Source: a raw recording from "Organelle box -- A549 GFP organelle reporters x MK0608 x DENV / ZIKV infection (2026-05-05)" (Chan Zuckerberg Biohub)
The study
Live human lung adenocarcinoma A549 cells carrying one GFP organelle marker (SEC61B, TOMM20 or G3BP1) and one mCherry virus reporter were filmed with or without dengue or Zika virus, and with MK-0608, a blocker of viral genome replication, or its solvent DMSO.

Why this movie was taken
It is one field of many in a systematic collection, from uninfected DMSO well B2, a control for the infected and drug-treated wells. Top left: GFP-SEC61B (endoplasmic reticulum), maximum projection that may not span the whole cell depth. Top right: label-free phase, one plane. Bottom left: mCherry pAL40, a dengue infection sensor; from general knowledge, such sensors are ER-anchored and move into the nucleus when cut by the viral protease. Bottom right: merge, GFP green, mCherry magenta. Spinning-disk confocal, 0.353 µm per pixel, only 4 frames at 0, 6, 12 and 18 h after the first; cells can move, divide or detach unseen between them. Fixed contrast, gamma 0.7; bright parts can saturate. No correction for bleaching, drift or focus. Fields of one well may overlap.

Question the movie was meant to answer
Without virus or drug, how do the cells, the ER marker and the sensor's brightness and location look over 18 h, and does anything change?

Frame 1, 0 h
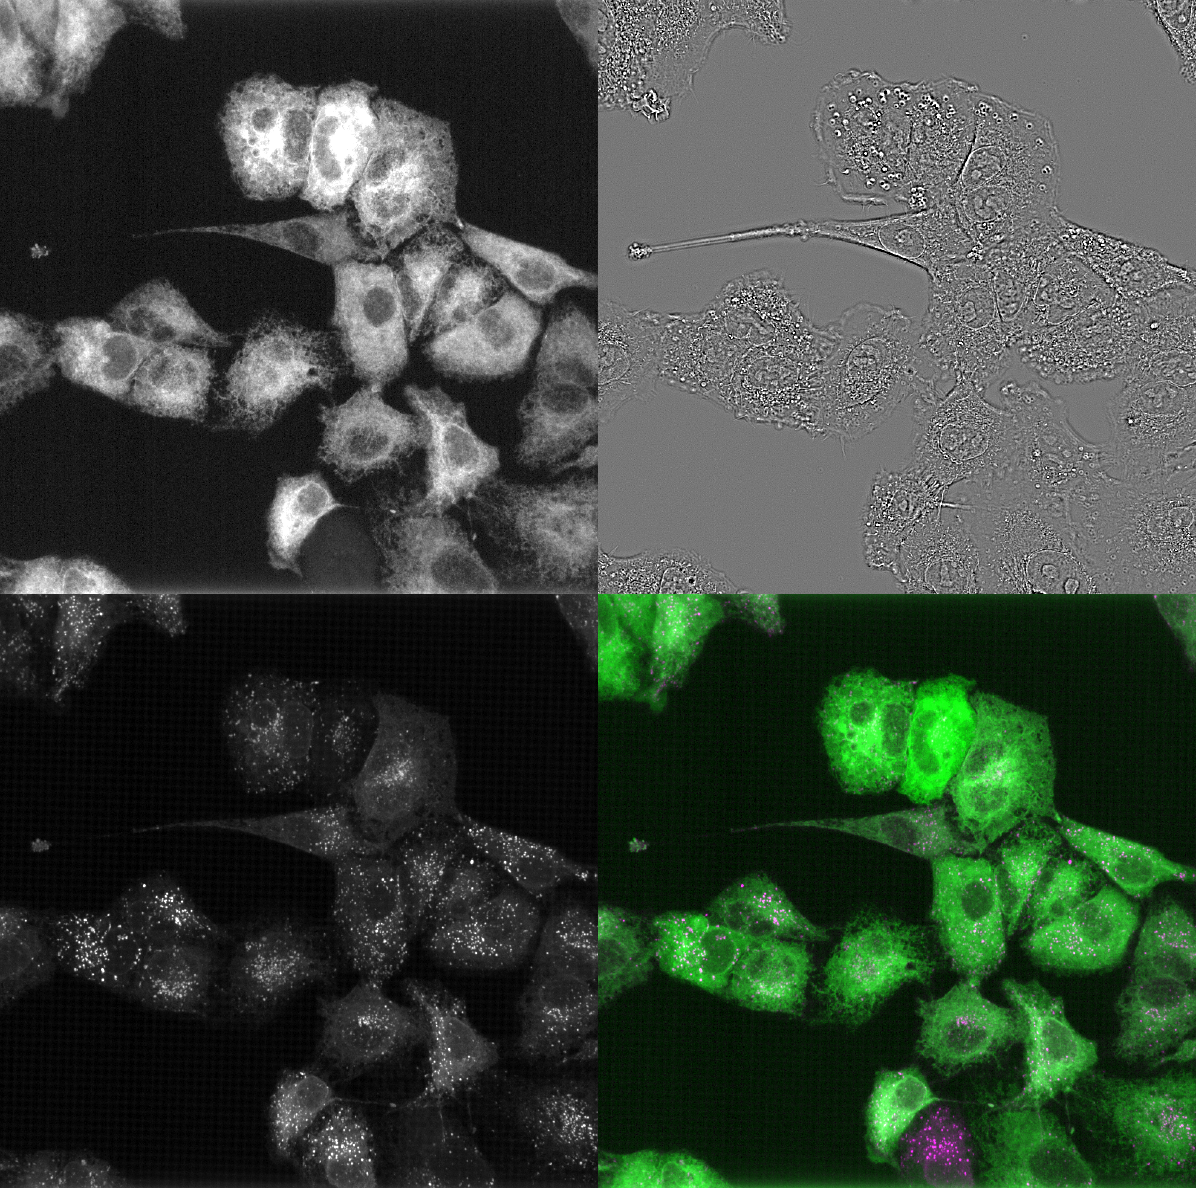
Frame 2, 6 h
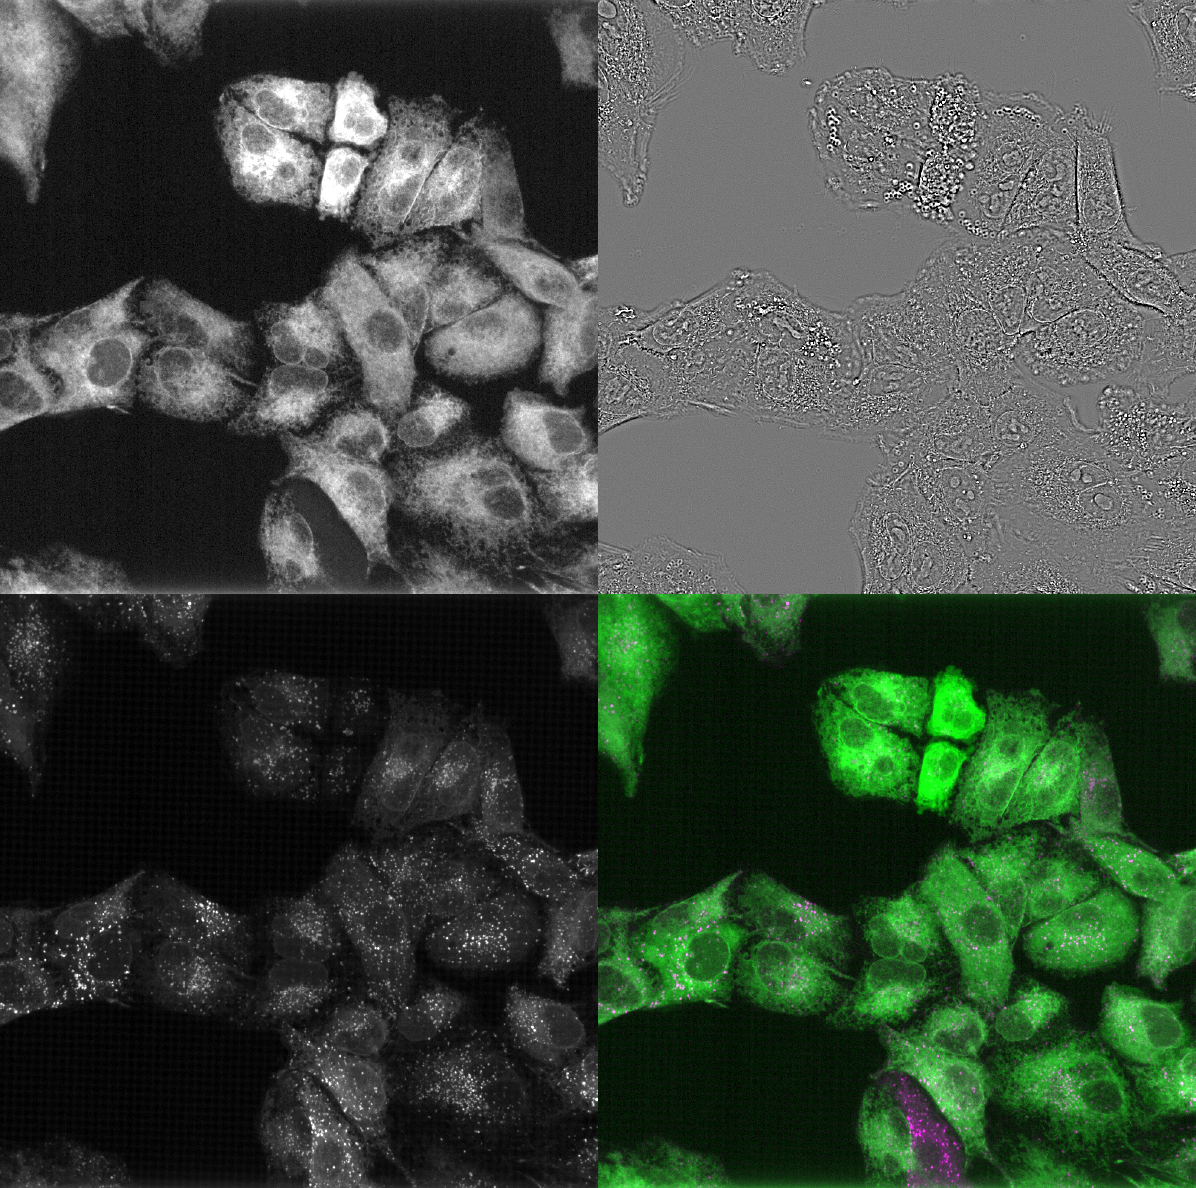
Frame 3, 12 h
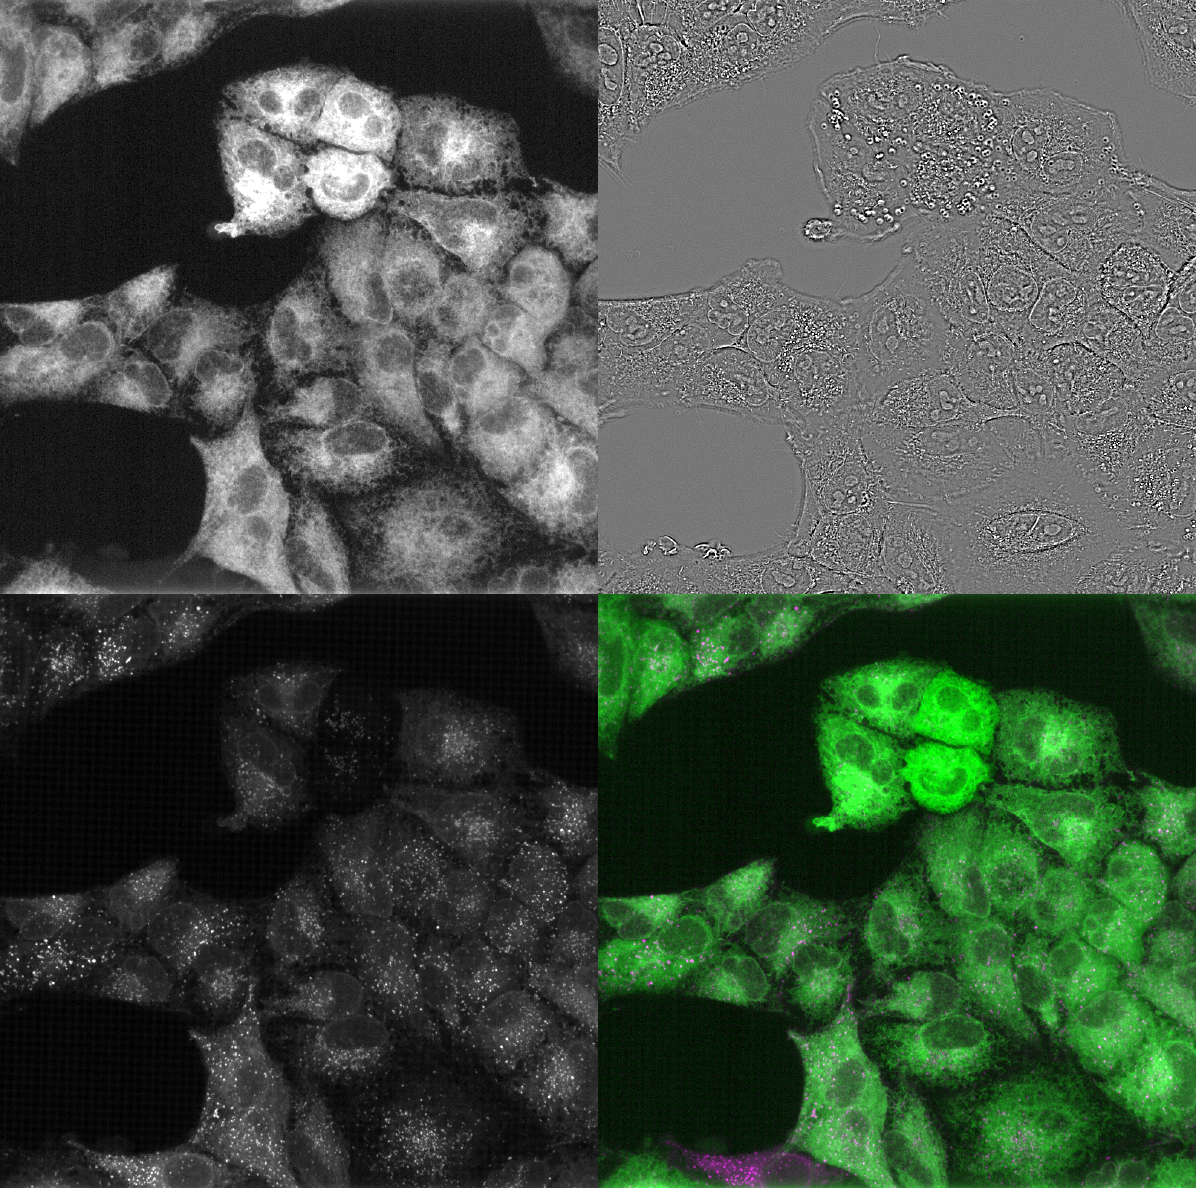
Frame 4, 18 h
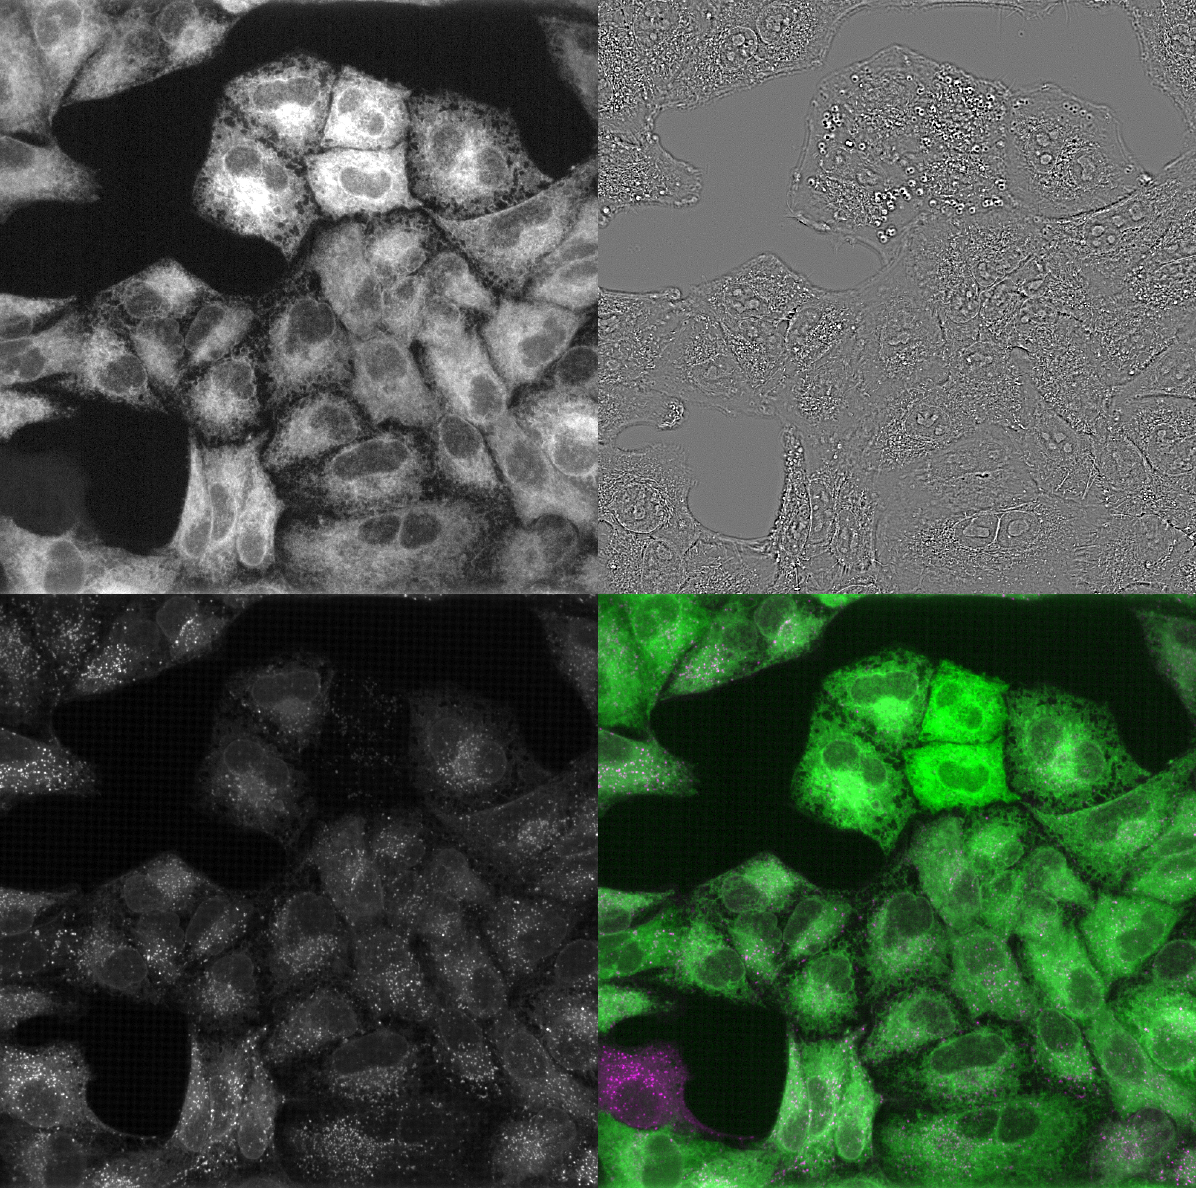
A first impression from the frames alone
Likely sister lineage keeps high SEC61B but loses most of its ER sensor. The frames show one very bright SEC61B cell replaced by two at 6 h. Both stay bright through 18 h while their sensor panel darkens until the pair looks like a hole beside its neighbours. The notes measured haze down about five-fold, puncta about two-fold, and total sensor at roughly 40% of its start, while total SEC61B did not fall. Division dilutes concentration but conserves the summed total, so net loss is inferred. The selective loss argues against a focus change or GFP bleed-through. Possible causes are silencing of the sensor transgene, selective ER turnover of the sensor, or competition between two overexpressed membrane proteins. In a screen, such a cell would be a sensor-blind spot that could not report infection.

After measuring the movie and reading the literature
A few cells lose the infection sensor unprompted
In an uninfected control well, one cell that was already dim for its red dengue sensor, and the two probable daughters in its place, faded to about 40% of their summed sensor over 18 hours while their green ER marker stayed bright; the cause was not tested, but stopped or reduced production of the sensor is most likely.

The cause of this fading is untested: nothing in four projected frames measures synthesis, degradation or lineage. What is seen is narrower.

At 0 h one cell of the upper cluster is the brightest for the ER marker SEC61B and the dimmest for the dengue sensor. By 6 h two compact, equally bright cells occupy its place and remain to 18 h. Sensor haze falls about four-fold and the summed signal to about 42%, while summed SEC61B, a lower bound, rises overall. Touching neighbours hold or gain sensor and field-wide haze is flat. Projection could have produced part of the first step, because summed SEC61B also falls by 6 h and the sensor sum is flat from 6 to 12 h. It does not explain the later divergence of the two reporters.

The decline is uncommon. In field_B_2_8, from the same well, two more cells clearly fade and a third, nearly empty, fades slightly. Four other fields show none among their SEC61B-bright regions.

The first reader's suggestion that two overexpressed ER proteins compete has real points in favour: all four decliners are SEC61B-bright, I found no ordinary cell in decline, and sensor-low tiles in these two fields are SEC61B-rich at 18 h. But at 0 h only 4 of 31 SEC61B-bright regions across six movies were sensor-poor; in the four other fields it was 0 of 20. Cells with no measurable sensor also occur at ordinary SEC61B, in B_3_8 and B_2_8, and the main field has the converse, a sensor-rich cell with almost no SEC61B. High SEC61B is therefore not sufficient, and is not needed for a cell to lack the sensor; whether it helps cause the loss remains open.

I favour reduced or stopped sensor production before filming, with leftover protein diluted and turned over (about 60%). Puncta outlasting haze fits mCherry lingering in lysosomes (PMC3931630), though the puncta were not identified. A clump in B_3_14 that may regain sensor in one part warns against assuming permanent shut-off.

Background silencing of a fluorescent transgene, with dilution through division, is established (PMC9183234). No paper accompanies the record, which does not mention this. Only the instance in this sensor is new. The practical inference is that a few cells may be unable to report infection and should not be scored as uninfected; no infected well was examined here.

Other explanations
1. Competition or selective turnover linked to high SEC61B (about 18%). For: all 4 decliners are SEC61B-bright; low-ratio tiles are 15-48% of SEC61B-high tiles in the main movie and 28-43% in B_2_8 (the ratio favours this by its denominator). At 18 h, low-sensor tiles have median SEC61B 641 against 340 (main) and 474 against 348 (B_2_8). Against: at 0 h only 4 of 31 SEC61B-bright regions in six movies had haze under 30 (main cell B counted apart from its merged neighbour; 3 in B_2_8); the other 27 had 46 or more. In B_2_4, B_2_3, B_3_14 and B_3_8, 0 of 20 were low at 0 h and 0 of 21 at 18 h (regions, not tracked cells). A binucleate SEC61B-bright B_2_8 cell kept region haze 93 > 105 > 119 > 151. Sensor-negative cells exist at ordinary SEC61B.
2. Fluctuation or selective degradation without SEC61B (about 15%). Not separable from stopped synthesis here. In B_3_14 a lower box of a sensor-poor clump rose 12 > 13 > 24 > 38 while an upper box fell 43 > 60 > 25 > 23; identities uncertain, but this may be a reversible case and speaks against permanent shut-off as a general rule.
3. Focus, thickness or projection (about 6%). May explain much of the 0-6 h step in the sum, not the 6-18 h divergence from SEC61B and neighbours.
4. GFP bleed-through or bleaching (about 1%). GFP-positive B_3_8 cells show zero red haze; bleaching would hit neighbours.
5. Pair not daughters of the 0 h cell (under 10%, overlaps the others): removes the 0 h comparison, not the later decline.

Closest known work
Nearest opened: PMC9183234 (keyword passages). CHO-K1 and K562 dual fluorescent reporters; spontaneous background silencing without recruitment; fluorescence decay modelled as mRNA/protein degradation plus dilution, with movie traces corrected across divisions. Same: loss of a fluorescent transgene by silencing, with residual protein fading through divisions. Differs: engineered adjacent reporters and recruited repressors, not an ER-anchored virus sensor in A549. Left as new: only the instance, in this sensor and line; silencing itself is not shown here.
PMC9640912 (opened, keyword passages): ER-anchored GFP/mCherry DENV protease reporter stably expressed in U2OS; passages read do not discuss loss in uninfected cells.
PMC3931630 (opened, passages): mRFP/mCherry fluorescence persists in lysosomes; bears on puncta only.
PMC5554207 (not opened, search abstract): epigenetic suppression of retroviral transgenes, mainly in pluripotent cells.

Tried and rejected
Bleed-through floor: I first took the red/green ratio of about 0.006-0.012 in fading cells as GFP leakage (half-lives 5-9 h); rejected because sensor-negative B_3_8 cells show about 0.000. Neighbour halo as source of the 0 h haze was not measured in the 0 h cell itself; the sisters' gap at 6 h reads 11.2 raw against about 26 raw inside, so a partial contribution remains possible. SEC61B level as a general predictor: not supported, though tile medians in two movies at 18 h point that way. A fixed box on the binucleate B_2_8 cell gave 177 > 56 > 81 > 90, a fall at first; its boxes sit on different parts of the cell, and the SEC61B-bright region measure rises instead. Boxes in other movies follow cells by eye. Literature searches found nothing direct on sensor loss in flavivirus reporter lines.

